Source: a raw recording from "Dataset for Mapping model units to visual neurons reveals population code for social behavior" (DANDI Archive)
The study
Lobula columnar (LC) neurons carry visual signals from the fly's optic lobe to its central brain, where the axons of each type converge in one optic glomerulus. The authors ask how LC types together encode the sight of a female and guide male courtship, using silencing, a neural network model and calcium imaging of five types (LC6, LC11, LC12, LC15, LC17).

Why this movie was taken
It is one of many recordings made to measure LC responses to visual stimuli; nobody chose it for what it shows. A head-fixed 4-7-day-old Drosophila male on an air-supported ball faced a screen on his right showing moving spots and an animated female. GCaMP6f (brighter when calcium rises) labels the axon terminals of one LC type, not named, in the right hemisphere. Left: fluorescence. Right: smoothed rise above each pixel's 25th percentile in this clip. Single-plane two-photon imaging; 200 frames, 0.3 s apart, each averaging 15 raw frames, from mid-session. Sideways motion was corrected; movement in depth and bleaching were not. Fine speckle is photon noise. Stimulus times and scale are not recorded; the picture may be rotated or mirrored.

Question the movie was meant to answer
Does calcium in these terminals change during the visual session, and if so when and where?

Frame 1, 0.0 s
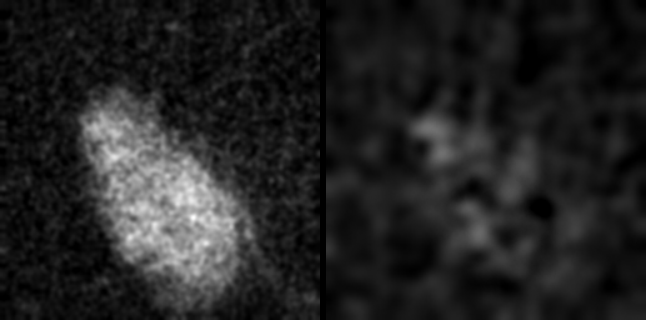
The labelled structure is one optic glomerulus, where the axons of a single LC type end together as a dense, elongated mass of terminals. Each LC cell spreads its dendrites over a patch of the lobula, so it samples a small part of visual space, and sends its axon here to contact central-brain neurons. From other work, a type comprises tens to a couple of hundred cells, and the retinotopic order of their dendrites is largely lost in most glomeruli. When a preferred object, such as a small moving spot, excites the dendrites, depolarisation reaches the terminals, opens voltage-gated calcium channels and drives transmitter release. GCaMP6f reports that calcium, rising within a few hundred milliseconds and decaying more slowly. The session asks whether spots or an animated female evoke such signals.

The terminals now appear to be near rest. GCaMP6f fluorescence fills the glomerulus and outlines its packed arbors, but this mostly reflects indicator amount and resting calcium. The rise map shows only weak patches, the clearest at the narrow end and another in the broad part, barely above photon noise. They could be slight activity in a few terminals, or noise; one frame cannot decide. A faint strand beside the broad end is possibly part of the axon tract.

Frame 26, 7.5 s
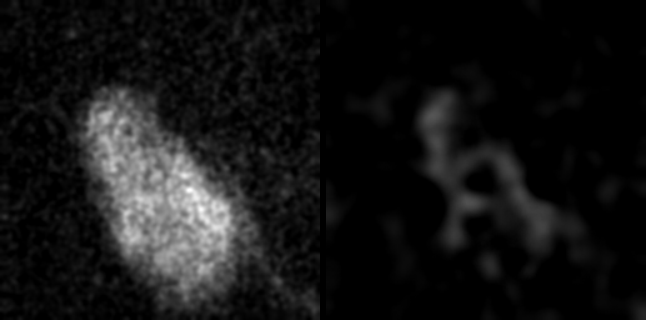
The terminals went through a calcium burst lasting about two seconds and then recovered. The rise built up from 1.5 s, spread over most of the glomerulus and peaked at 2.1 s, when mean fluorescence stood roughly a quarter above rest. A compact hotspot on one flank of the broad part led at 2.1-2.4 s, bright in raw fluorescence too, with the narrow end next. A thin bright streak also crossed the broad part at 2.1 s, probably a branch or row of boutons. Calcium fell by more than half by 3.0 s, then tailed off to baseline by about 5.4 s. Once channels close, buffering, extrusion and GCaMP6f unbinding would explain the fast fall; the tail suggests weak continued input to some axons.

The uneven pattern suggests that some axons, or some of their branches, were driven harder than others, probably by a stimulus crossing part of the visual field, though spontaneous or movement-related input is possible. By 7.5 s a weaker, branching rise has appeared along the narrow end and flank of the broad part. The background has dimmed over the whole field at the same moment, so the map understates this rise, and a small second response is now likelier than a depth shift.

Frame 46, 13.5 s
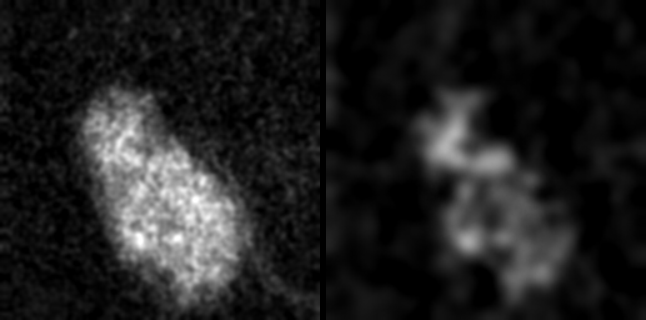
The terminals have fired up again after several quiet seconds. The weak rise at 7.5 s first strengthened, spreading through the narrow end and middle at 7.8 s; it was low at 8.1-8.4 s, reappeared weakly at 8.7-9.0 s and then ended. The rise map went almost black at 8.1-8.4 s mainly because the background dropped across the whole field, including outside the tissue. Stray screen light can enter two-photon detectors (PMC7899518), so a darker picture on the screen is a possible cause, and this small response may have been visual. The terminals then stayed near rest until 12.9 s.

From 13.2 s calcium rises, and by 13.5 s it is up across much of the glomerulus, most strongly in the narrow end, where it meets the broad part, and in the flank hotspot of the broad part. Raw fluorescence brightens at the same places while the glomerulus keeps its outline, which argues for calcium entry over a depth shift.

So abrupt a rise in so many terminals suggests that many LC cells were depolarised nearly together, probably by a visual stimulus. The hotspot lies where it did at 2.1-2.4 s, so the same axons were probably recruited again, now with a stronger contribution from the narrow end's base. Behavioural-state input or spontaneous activity remains possible.

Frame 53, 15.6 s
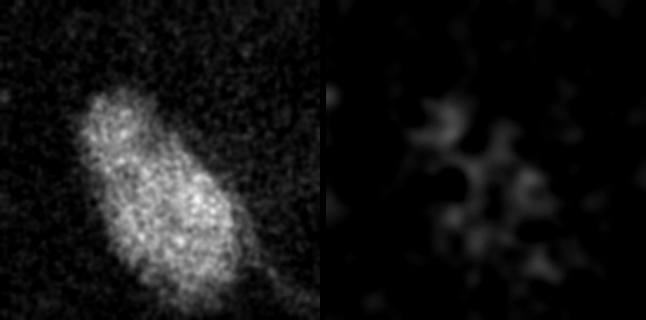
The terminals held their calcium up for about a second and have since recovered only partly. The rise stayed widespread from 13.5 to 14.4 s, had dropped to less than half by 14.7 s, and then lingered at that low level; at 15.6 s a weak rise still covers parts of the narrow end and broad part. GCaMP6f usually decays within several hundred milliseconds, so the plateau suggests continued spiking or repeated calcium entry rather than one brief burst, and the residue suggests that some axons still receive weak input.

The narrow end's base and the flank hotspot were repeatedly among the strongest sites until 14.4 s, which supports real activity in particular terminals. The finer branching and ring-like patterns changed from frame to frame and are probably noise, not calcium moving between axons. The decline shows no clear direction across the glomerulus, so nothing here reveals a stimulus path.

The broad tip was distorted at 13.8-14.1 s, so brain movement probably altered the finer pattern during the plateau.

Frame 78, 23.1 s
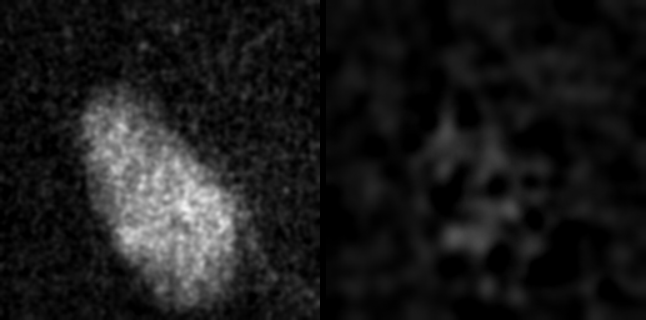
The terminals stayed partly active after the plateau, gave one more widespread burst, and have since quieted. From 16.8 to 19.2 s a compact spot on the broad part's flank, opposite the probable axon tract, stood out repeatedly in the rise map, most strongly at 17.4 and 18.0 s when it was also bright in raw fluorescence. The narrow end and middle joined more weakly, and by 20.4 s all had dropped close to baseline.

At 21.3 s calcium then rose through the narrow end, middle, hotspot and broad part within one 0.3 s step, nearly as high as at 13.5 s, and raw fluorescence brightened with it. It fell by nearly half in the next step and was gone by 22.5 s, which fits a brief volley shared by many LC cells.

GCaMP6f decays too fast for one brief burst to explain the two seconds of hotspot signal, so those axons probably received sustained or repeated input. Such local activity would fit a few LC cells driven by a small object in their part of the visual field, while the 21.3 s burst recruited many more; spontaneous firing remains possible for both. The faint patches at 23.1 s shift between frames and are not convincing responses.

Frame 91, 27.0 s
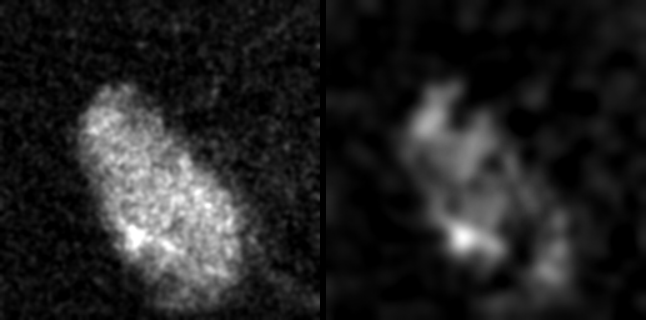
The terminals have fired again, abruptly, after more than three seconds near rest. The faint patches at 23.1 s were gone by 23.7 s, and the glomerulus stayed close to baseline through 26.4 s. By 27.0 s, within 0.6 s, calcium is up strongly in a compact spot on the broad part's flank opposite the probable tract, with a short extension inward. The narrow end follows, with a weaker rise through the middle and another patch toward the broad end on the tract side.

The spot and its extension are also bright in raw fluorescence, so they are probably a cluster of boutons or a branch with strong calcium entry. The spot lies about where activity stood out at 13.5 and 16.8-18.0 s, suggesting that the same axons are recruited repeatedly, perhaps by a recurring stimulus, though more indicator or stronger calcium influx there could also explain it. The broad tip looks slightly altered, so a small depth shift may contribute, but it would not easily produce so bright a focus.

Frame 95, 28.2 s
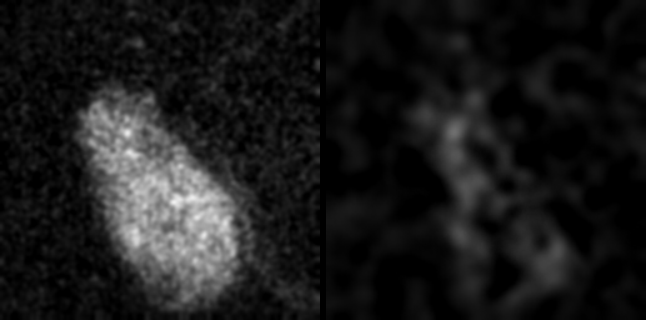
The terminals' response peaked by about 27.3 s and has now largely decayed, so this was a short burst rather than the plateau of 13.5-14.4 s. At 27.3 s calcium was still high in the flank hotspot, had strengthened at the narrow end, and now reached along the tract-side flank, so more axons or branches had probably joined. By 27.6 s the rise had fallen sharply nearly everywhere, and by 28.2 s only faint patches remain.

A fall this quick, with no hold, fits input that stopped soon after the peak, leaving buffering, extrusion and GCaMP6f unbinding to bring the signal down. The hotspot stayed visible in raw fluorescence through 27.9 s while its inward extension was lost earlier. It may outlast its neighbours simply because it started higher, though a little extra firing there is possible. Its stepwise fading in one place fits calcium decay better than a depth shift.

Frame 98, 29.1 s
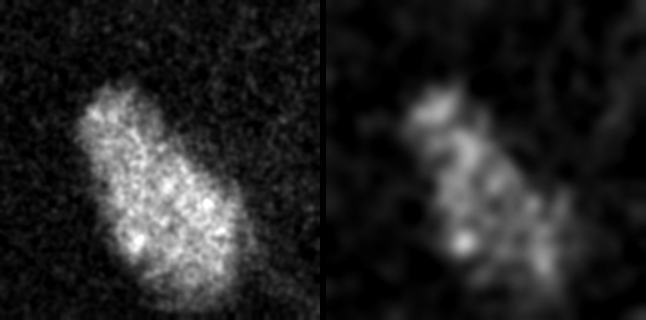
The terminals are being driven again, less than a second after the last burst faded, but this time calcium builds in steps instead of jumping. At 28.5 s the flank hotspot opposite the probable tract recovered first and most clearly, with a weaker rise through the narrow end and middle. By 28.8 s the hotspot was stronger and the flank above it had joined. By 29.1 s the rise covers most of the glomerulus, with the hotspot, the narrow end and the tract-side flank strongest.

A climb over about 0.9 s suggests input that grew or recruited more LC axons over time, perhaps as an object moved or enlarged in view; GCaMP6f summing calcium from ongoing spikes would also produce a ramp. The hotspot's return in raw fluorescence again favours the same boutons being recruited repeatedly. The 28.2 s low may therefore have been a lull within a longer episode. The tract strand fades meanwhile, so a slight depth shift may alter the finer pattern.

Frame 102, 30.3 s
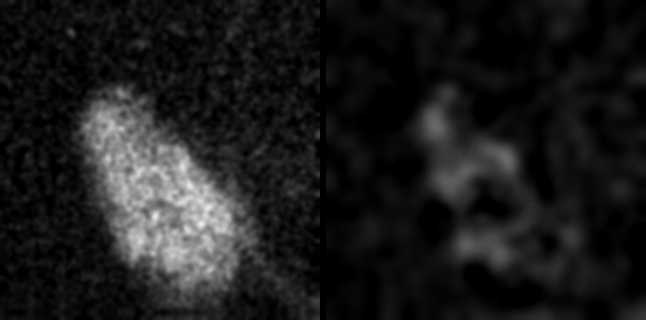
The terminals reached the top of their stepwise climb at about 29.4 s and have since let most of that calcium go. At the peak, the narrow end jumped ahead of every other site, and the flank hotspot opposite the probable tract widened into a band reaching inward, resembling its extension at 27.0 s. Both sites brightened in raw fluorescence too, so more boutons or branches probably joined there.

Calcium then fell in steps, with the narrow end dropping most sharply by 29.7 s, the band lasting until then and weakening by 30.0 s, and only dim patches left by 30.3 s. This decline is more gradual than the collapse at 27.6 s, which suggests that some axons kept firing as input waned, although GCaMP6f's own decay could account for much of it.

The strong narrow end so late in the ramp fits a shifting mix of active LC axons, but it cannot be read as a stimulus path. The tract strand reappeared from 29.4 s, so a slight depth shift may still colour the finer pattern.

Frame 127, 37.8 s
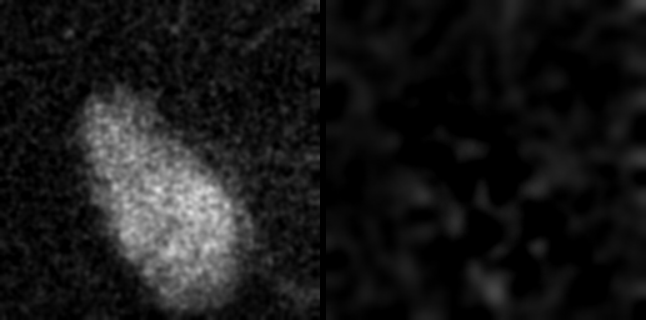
The terminals produced a smaller second rise after the large burst, then settled into a quiet spell. Calcium had fallen to about a third of its peak by 30.3-30.6 s but climbed again to a modest maximum at 31.2 s, with the narrow end's base and much of the broad part raised, and had faded by 32.1 s. Because the signal turned upward, some LC axons were probably re-excited rather than simply decaying slowly. At 31.5 s a small focus on the tract-side flank was also bright in raw fluorescence, while the opposite-flank hotspot no longer stood out.

The haze at 32.1-32.7 s came from a brighter background over the whole field, not from the terminals. From 34.2 to 37.8 s the terminals stayed near rest, apart from a faint, brief rise at 36.9 s that included the hotspot. The axons probably lacked an effective stimulus, although reduced responsiveness after repeated firing would look the same. The tract strand has faded, another strand shows beyond the narrow end and the broad tip is altered, so the imaged depth probably shifted slightly; small responses could be missed.

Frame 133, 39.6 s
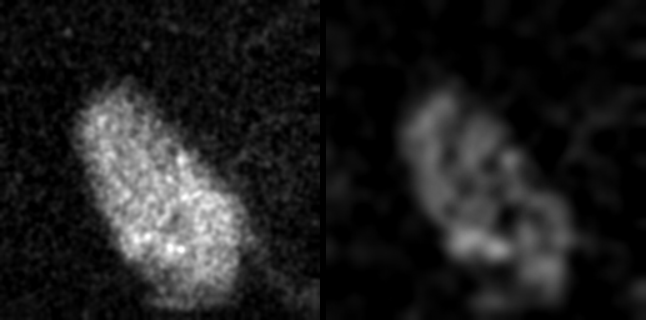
The terminals have ended their quiet spell with another stepwise calcium climb. They stayed near rest through 38.7 s. At 39.0 s a weak rise appeared at the narrow end, through the middle and at the flank hotspot opposite the probable tract. By 39.3 s it covered most of the glomerulus fairly evenly, and by 39.6 s the hotspot and its inward extension had pulled ahead. A ramp over about 0.9 s, like that at 28.5-29.4 s, suggests growing input or recruitment of more LC axons, with GCaMP6f summing calcium from continued firing.

The hotspot and a small focus on the tract-side flank are also bright in raw fluorescence, so these are probably boutons with strong calcium entry. The hotspot's return after several quiet seconds strengthens the case that the same axons are recruited repeatedly. The terminals clearly remained able to respond, which favours missing input for the lull, although recovery from adaptation is possible. The broad tip and a dark gap in the broad part have changed, so a slight depth shift may alter the finer pattern.

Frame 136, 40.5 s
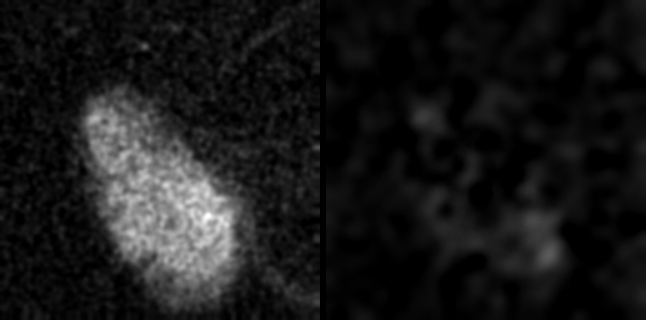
The terminals' calcium climb ended at about 39.6 s, and the response has since lost about two-thirds of its height. The largest drop came within the next 0.3 s, when the flank hotspot opposite the probable tract lost its brightest boutons in raw fluorescence, although its band remained one of the strongest sites in the rise map. By 40.2 s weaker activity lingered there and along the narrow end, and by 40.5 s the hotspot no longer stood out. A fast fall with a short tail fits LC input weakening soon after the peak, with buffering, extrusion and GCaMP6f unbinding clearing calcium; these frames do not require continued firing.

A faint patch remains on the tract side near the broad end. A rise was present near there throughout the decline, so a few axons may still be weakly active. The tract and the strand beyond the narrow end are now clearer, and the glomerulus's edge near the former hotspot is notched, so a slight depth shift may have exaggerated the hotspot's loss.

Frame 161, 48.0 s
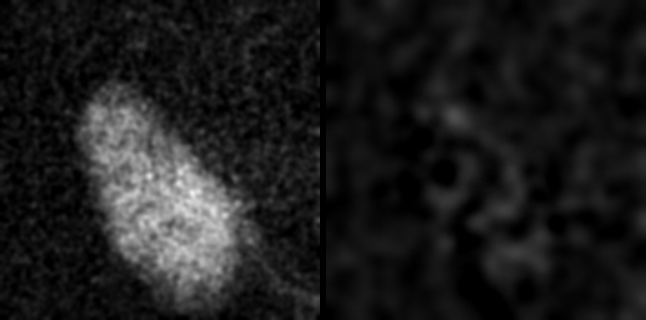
The terminals kept a weak calcium rise for almost another second before coming to rest. From 40.8 to 41.4 s patches in the broad part, at the flank hotspot opposite the probable tract and along the narrow end stayed at a third to nearly half of the 39.6 s peak, and the signal rose slightly rather than fell. That is longer than GCaMP6f alone should need, so some LC axons probably received weak further input. The signal dropped at 41.7 s and was at baseline by 42.3 s.

From then to 47.4 s the terminals stayed at rest, with only weak patches that changed place, as expected of photon noise. No burst like the earlier ones occurred in this stretch. The LC axons probably lacked an effective stimulus, though adaptation is possible.

At 47.7-48.0 s a slightly stronger rise runs from near the narrow end through the middle to the broad part. It is hardly above noise, the hotspot does not lead and raw fluorescence barely changes. The background over the whole field is also slightly brighter, so this may not be calcium at all.

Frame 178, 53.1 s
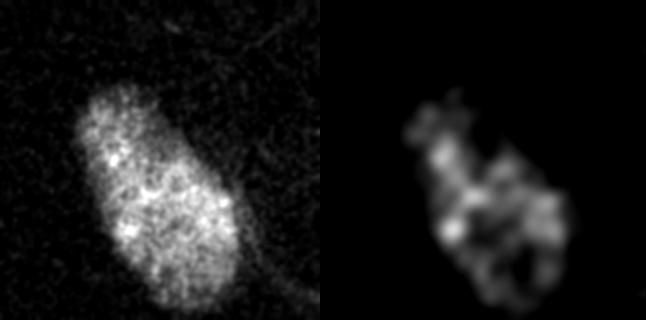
The terminals fired in two widespread bursts separated by a quiet spell. The faint 48.0 s rise had faded by 48.3 s, so it was not clearly an onset. At 48.9 s calcium was abruptly up in the flank hotspot opposite the probable tract, the narrow end, the middle and parts of the tract-side flank, and it had fallen by more than half 0.3 s later. LC input was therefore brief, and the axons were near rest from 49.5 to 52.5 s.

The second burst began at 52.8 s, and by 53.1 s it is stronger than the first. The base of the narrow end, its junction with the broad part, the tract-side flank and a spot on the opposite flank lead, all with bright boutons in raw fluorescence. This spot lies slightly nearer the narrow end than the usual hotspot, which is weak at 53.1 s, so neighbouring axons or a small local movement may account for it. Part of the broad part's interior beside the hotspot rises less both times. It joined earlier bursts, so its axons are probably driven less now.

The background dims over the whole field as calcium climbs from 52.8 s. The dark surround therefore does not help to prove calcium entry, but the terminals brighten against a falling background, so their response is real and the map understates it. Less stray light from the screen is a possible cause; if so, a large dark object may be driving the LC cells.

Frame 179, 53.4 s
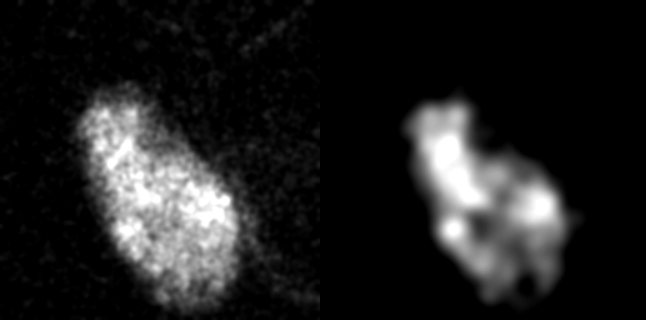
The terminals' calcium is still climbing, so LC input probably continued past 53.1 s and spread to more axons or branches. In 0.3 s the separate foci at the base of the narrow end and at its junction with the broad part have merged into one strong band, and the rise has reached the narrow tip. The tract-side flank has also intensified around a compact focus. Raw fluorescence shows a short bright streak in the narrow end, perhaps an axon branch or a row of boutons, and a bright cluster on the tract-side flank.

The flank spot opposite the tract gained less area, but the usual hotspot site just beyond it is now rising. As at 29.4 s, the narrow end surges after the opposite flank is already active, which suggests that the axons ending there are recruited later or need stronger drive; two cases cannot establish an order. The interior beside the hotspot still lags, so recruitment is uneven. The whole field's background keeps falling, which is enough to explain the slightly dimmer tract, so there is no sign of a depth shift here.

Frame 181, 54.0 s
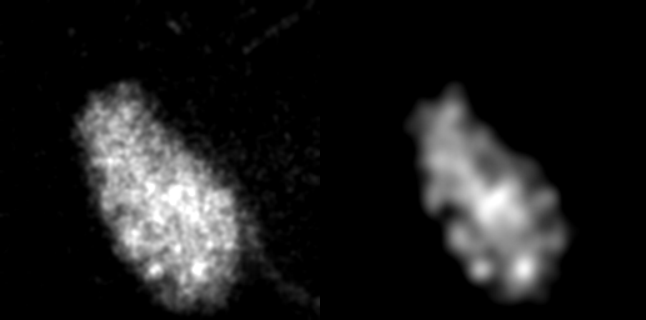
The terminals' response peaked at about 53.7 s and is now declining, but unevenly: the leading axons are losing calcium while other sites hold or gain it. The peak was at least half above resting fluorescence, and the dimmed background makes that an underestimate. At 53.7 s the narrow end was still intensifying, a compact focus appeared in the middle of the broad part, and the flank hotspot lengthened toward the broad tip. By 54.0 s the narrow end, the hotspot and the tract-side focus had all fallen sharply. The middle of the broad part stayed high, and a focus near the broad tip had strengthened; bright boutons in raw fluorescence match both sites.

A delayed rise in the interior suggests that a second set of axons or branches was recruited late, perhaps as a stimulus moved or grew. The tract and the strand beyond the narrow end look slightly sharper, so a small depth shift may have exaggerated this redistribution, and it is not evidence of calcium spreading between axons.

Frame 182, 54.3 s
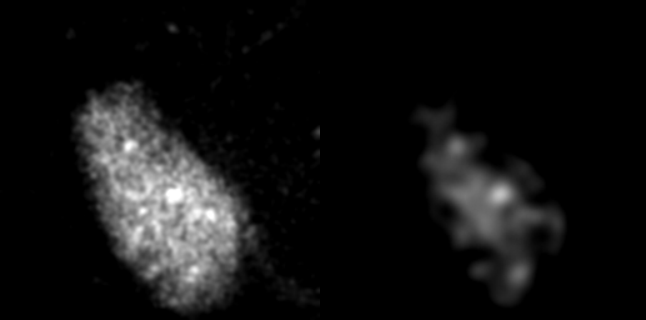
The terminals are now losing calcium almost everywhere, including at the sites that peaked late, so the strong drive to these LC axons has probably weakened. Within 0.3 s the rise has dropped across the narrow end, the tract-side flank and the flank opposite the tract, and the focus near the broad tip has lost much of its strength. The background over the whole field is still at its lowest, so the map exaggerates how far calcium has fallen; the real loss is probably a third to a half. A fall of that speed fits closing calcium channels, buffering and GCaMP6f unbinding. If the dim background does mean a darker screen, calcium is falling while the screen stays dark, as would happen if the object stopped growing or moving, or the cells adapted.

One compact focus in the middle of the broad part fades least. It matches a bright spot in raw fluorescence that was already there at 54.0 s, so it is probably a bouton cluster that started high or received slightly longer input. The wider interior rise around it has shrunk, so the late recruitment was brief. A small spot at the base of the narrow end stands out in both signals, but one frame cannot separate local firing from noise.

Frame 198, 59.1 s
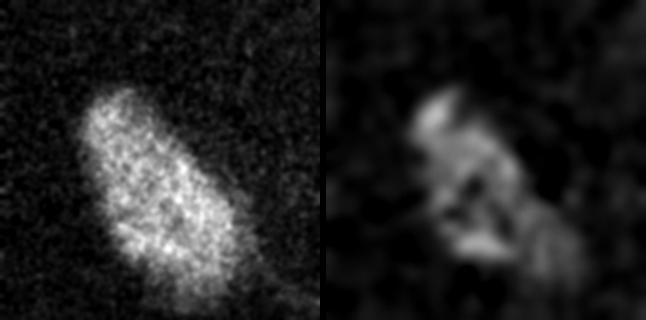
The terminals have responded again after about three seconds near rest. The previous response had a tail: at 54.6 s a rise still filled the narrow end's base, the middle and the broad tip, it had halved by 54.9 s and was almost gone by 55.2 s. The map looks stronger at 54.6 s than at 54.3 s, but the background was recovering over the whole field, so this need not be new firing. Only faint, shifting patches followed through 58.5 s.

Calcium begins to climb at 58.8 s and by 59.1 s is up across much of the glomerulus. The narrow tip and the flank hotspot opposite the probable tract lead, with a broader rise along the tract-side flank. Raw fluorescence brightens at these sites, and the hotspot's return again suggests that the same axons are recruited repeatedly, probably by a recurring stimulus. The background is steady this time, so a burst does not need the dimming seen in the last one.

Part of the interior rises less and overlaps a dim gap in raw fluorescence, so few labelled terminals may lie there at this depth. The broad tip is dim, and some rise extends past the tract-side border near the tract. Depth movement may therefore account for part of this pattern, less easily for the bright hotspot.

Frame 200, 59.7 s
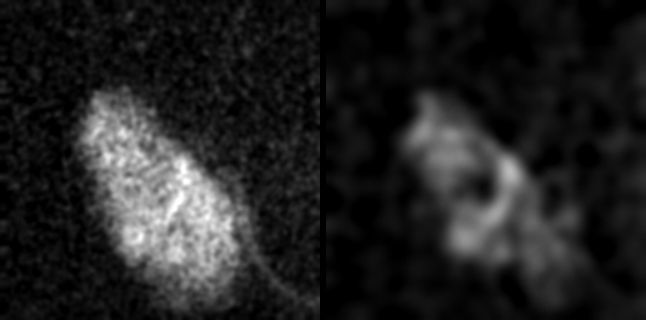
The terminals' response peaked at about 59.4 s and is now declining unevenly. At the peak, calcium had risen further at the narrow tip, its junction with the broad part and a tract-side focus, while the flank hotspot drew into a compact spot, also bright in raw fluorescence. By 59.7 s the tip, junction and hotspot have dropped sharply, fitting weakening LC input and calcium clearance. The tract-side focus stays high and now continues inward as a curved band, matched by a thin bright streak in raw fluorescence. A streak of the same shape crossed the same place at the 2.1 s peak, so it is probably a real branch or row of boutons that fires in some bursts.

However, the tract has sharpened abruptly, and at 59.4 s the narrow end's edge was ragged with faint rise outside it, so movement may have helped bring that branch into focus.

Across the clip, these terminals fired in repeated, brief, widespread bursts, nearly always including the flank hotspot. Without stimulus times, visual drive remains probable but unproven; the field-wide dimming during the largest burst is the only hint of what was on the screen.

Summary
LC neurons gather visual input through their dendrites in the lobula and send axons to one glomerulus, where calcium entering the terminals triggers transmitter release onto central-brain neurons. GCaMP6f showed these terminals alternating between near-rest and brief, widespread calcium rises. Bursts peaked at 2.1 s, 13.5 s (with a plateau to 14.4 s), 21.3 s, 27.3 s, 29.4 s (a stepwise climb, with a smaller rise at 31.2 s), 39.6 s, 48.9 s, 53.7 s and 59.4 s. Most raised mean fluorescence by about 20-35%; the 53.7 s burst was the largest by far, at least 50%. A smaller rise came at 7.8 s, and a small group of terminals stayed active or fired again at 16.8-19.2 s.

Most rises developed within about a second. Some fell as fast, as expected when input stops and calcium is buffered and pumped out while GCaMP6f unbinds; others left weak tails of one to several seconds that suggest continued input. Quiet spells, as at 34.2-38.7 s (apart from a faint rise at 36.9 s) and 42.3-47.4 s, probably reflect missing effective input, since the terminals responded again afterwards. A flank hotspot opposite the probable tract was often among the strongest sites.

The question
Partly answered. Calcium clearly changes: the terminals are near rest at 37.8 s, but at 27.0 s and 53.4 s the rise is strong and matches bright boutons in raw fluorescence. The timing is also clear. The location is less certain. The flank hotspot, narrow end and tract-side flank recur, but depth shifts could alter the finer pattern, as at 59.7 s, when the tract sharpened alongside a curved band. Without stimulus times or ball movement, the movie cannot show that vision caused any burst, or whether spots or the female did. Changes of the background over the whole field distort the rise map: it understates calcium at 7.5-8.4 s and 52.8-54.6 s.

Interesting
1. The same flank hotspot recurs (2.1, 13.5, 16.8-19.2, 27.0, 29.4, 39.6, 48.9, 53.7, 59.4 s; at 53.1 s a neighbouring spot led). Certain axons may be driven more often or harder, or may hold more indicator or calcium channels. I am fairly sure of the recurrence, but not its cause. Sparse labelling, with a calcium-independent red marker and volumetric imaging, could test this.

2. Sites peak at different times within a burst: the narrow end surged after the opposite flank was active at 29.4 and 53.4 s, and the interior stayed high at 54.0 s as both fell. The glomerulus may keep some spatial order, or its axons may differ in threshold. Confidence is low to moderate because depth shifts interfere. Mapping each site's receptive field in fast volumes would help.

3. The largest burst coincided with a uniform dimming of the background, from 52.8 to 54.6 s, as did the small rise at 7.5-7.8 s. Similar dimming accompanies responses in three of four other recordings from this dataset, while in the fourth a deep dimming brings no clear response. Stray screen light can enter two-photon detectors (PMC7899518), so a large dark object on the screen is a plausible driver. The coincidence is clear, its cause a guess; the bursts at 27-29 and 59 s had no dimming. Stimulus logs would settle it.

4. Response shapes differ: a plateau at 13.5-14.4 s, near single-step bursts at 21.3 and 48.9 s, and ramps at 28.5-29.4 and 39.0-39.6 s. They may reflect different stimuli, or behavioural state altering gain. Repeating known stimuli while tracking walking, plus recordings in darkness, could separate these.

